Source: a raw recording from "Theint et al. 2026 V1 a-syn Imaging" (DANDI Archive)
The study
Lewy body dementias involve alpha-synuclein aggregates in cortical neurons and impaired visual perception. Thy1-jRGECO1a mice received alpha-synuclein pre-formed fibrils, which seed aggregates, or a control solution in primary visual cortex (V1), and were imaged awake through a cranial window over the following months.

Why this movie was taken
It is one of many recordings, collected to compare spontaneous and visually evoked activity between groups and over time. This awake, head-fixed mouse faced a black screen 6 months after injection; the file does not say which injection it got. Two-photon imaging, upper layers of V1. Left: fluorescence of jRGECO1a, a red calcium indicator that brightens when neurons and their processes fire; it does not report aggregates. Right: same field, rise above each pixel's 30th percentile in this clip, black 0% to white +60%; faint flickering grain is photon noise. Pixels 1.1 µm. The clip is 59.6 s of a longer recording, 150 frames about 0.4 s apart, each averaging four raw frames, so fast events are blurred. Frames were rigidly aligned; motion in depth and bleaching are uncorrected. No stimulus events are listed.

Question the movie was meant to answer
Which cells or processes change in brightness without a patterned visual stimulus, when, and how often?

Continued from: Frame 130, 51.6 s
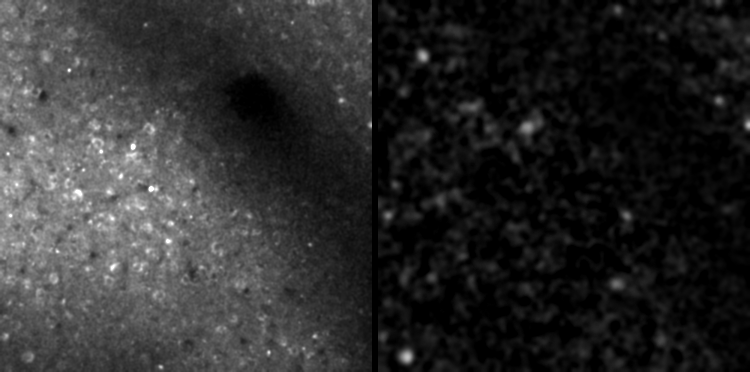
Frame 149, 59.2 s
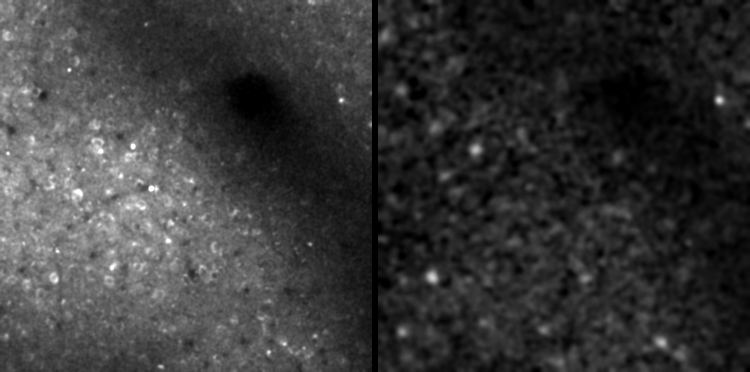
V1 hands activity from one set of neurons to another twice over, while the neuropil pulses rather than staying raised. The somata of 51.6 s are mostly gone by 52.8 s. A ring-shaped soma near the field's edge is strong at 54.0 s, and a close neighbour, the cell that also fired at 7.2 and 9.6 s, replaces it at 55.2 s. That neighbour is absent at 56.8 s, faint at 58.0 s and strong from 58.4 s to now, with its raw ring brightening, so it fired in two further episodes. A corner soma flares at 58.8 s and is dimmer now. A dense-patch soma, moderate at 52.8 and 54.0 s and faint afterwards, is also strong now, suggesting renewed spiking.

Neuropil peaks at about 53.2, 54.0, 55.2, 57.2 s and now, each time 7 to 11% above rest, and drops back to about 1 to 3% between peaks. Fine structure stays normal, favouring repeated short volleys of shared synaptic or arousal-related input. At 56.8 s almost no soma stands out, so neuropil and somatic firing are not tightly coupled. The signal across the vessel comes from a compact spot beside the cell active at 4.8 s; I cannot call that spot a soma.

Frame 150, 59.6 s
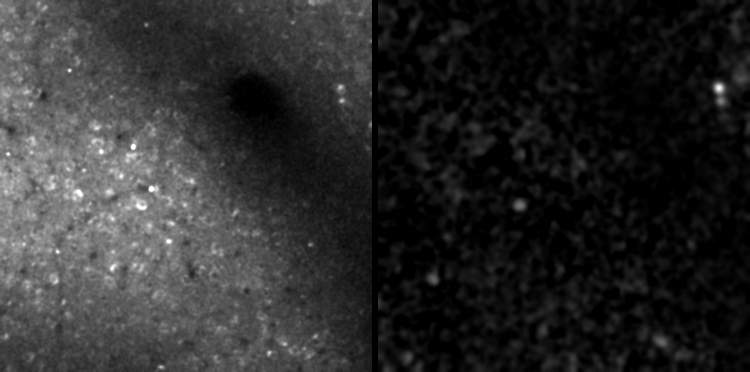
V1's last neuropil pulse ends within 0.4 s as the active set of neurons changes again. Tissue on both sides of the vessel shadow falls from about 10% above its resting level to 3 to 5%. The overall pattern of rings, bright spots and capillary gaps is as similar between these two frames as between any neighbours in the clip, so this is more probably the end of shared input, with calcium clearance, than a depth shift.

The dense-patch soma's ring fades from view, leaving a compact bright spot that may be stored indicator; its signal probably cleared after a short burst. The edge soma dims to a weaker signal as its raw ring fades, which fits clearance too, as does a corner cell's partial fading. A different ring-shaped soma, closer to the vessel shadow, brightens in both views against the falling neuropil, so it probably spiked.

Across the vessel, a compact cell beside the bright spot nearly doubles its brightness and outshines the spot, which weakens. It is the same cell that fired at 4.8, 38.0, 39.6 and 46.0 s, so this is very probably another of its bursts rather than a structure revealed by refocusing.

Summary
Upper-layer V1 neurons and their processes carry spontaneous activity, presumably driven by recurrent, thalamic and arousal-related input. Spikes let calcium in, jRGECO1a brightens, and clearance dims it again; in Thy1 lines the signal halves in about 110 to 180 ms [PMC6181368], so events lasting a second or more probably contain several spikes.

Activity was sparse and changed hands constantly, typically with about four somata, and never more than about fifteen, clearly active in a frame. A soma near the vessel shadow fired repeatedly from 7.6 to 9.2 s, a scattered group of about fifteen was active at 12.8 s, two somata responded strongly at 26.8 s, about ten at 42.8 s and about twelve at 48.8 s. V1 was quietest at 24.4, 33.2, 37.2 and 39.2 s.

Neuropil rose and fell broadly, between about 10% below and 17% above its resting level, often within 0.4 s, as at 7.2, 27.2, 51.2 and 59.6 s. Fine tissue structure did not change during these swings and small bright spots did not brighten with them, so they are probably calcium signals from shared input rather than focus or illumination changes. Real movement occurred at 10.8 to 12.4, 22.4 and 34.4 to 34.8 s, with slight shifts around 42.4 to 43.6 s; only there is the background untrustworthy.

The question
The movie answers this in large part for this field. Individual somata brighten without a patterned stimulus, usually a few at a time, for about 0.4 to 2 s, and several recur. A cell across the vessel is the most frequent, with about eight clear episodes in the minute (4.8, 10.4, 17.6, 33.6, 38.0, 39.6, 46.0 and 59.6 s), the largest nearly tripling its brightness. A dense-patch soma had three strong bouts, beginning at 12.8, 34.8 and 42.8 s. An edge soma fired around 7.2, 9.6, 49.2, 55.2 and 58.8 s, and a cell with visible arms at 0.4 and 31.2 s.

Exact rates remain uncertain, because 0.4 s sampling blurs bursts and movement can hide events. One animal of unknown injection cannot test alpha-synuclein's effect.

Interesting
1. Somatic firing and neuropil are moderately coupled, with exceptions. Across frames without movement, more somata were active when neuropil was high (correlation about 0.55), but neuropil was raised at 56.8 s with almost no active soma, and the cell across the vessel fired mostly when neuropil was low. Elsewhere in mouse V1, neuropil is coherent over at least 200 µm and more strongly correlated than cell firing [PMC5519560], suggesting input shared by many processes but filtered by individual cells. Confidence is moderate; uneven neuropil can leak into somatic signals. Pupil and running records, with a calcium-insensitive second fluorophore, would separate arousal from focus.

2. Adjacent neurons can take turns. Near the field's edge one ring-shaped soma is strong at 12.8 s and its touching neighbour at 15.2 s; another close pair swaps between 54.0 and 55.2 s. This could reflect different inputs or local inhibition, or chance. Confidence is low. Cross-correlation over the full recording against time-shuffled data, then silencing interneurons, would test it.

3. One neuron shows thin arms at both 0.4 and 31.2 s, fading over the next frames. They are probably proximal dendrites filled by backpropagating spikes or local input. Confidence is moderate that it is the same neuron, low on the mechanism. Fast, sparsely labelled volumetric imaging of soma and dendrites together would tell.

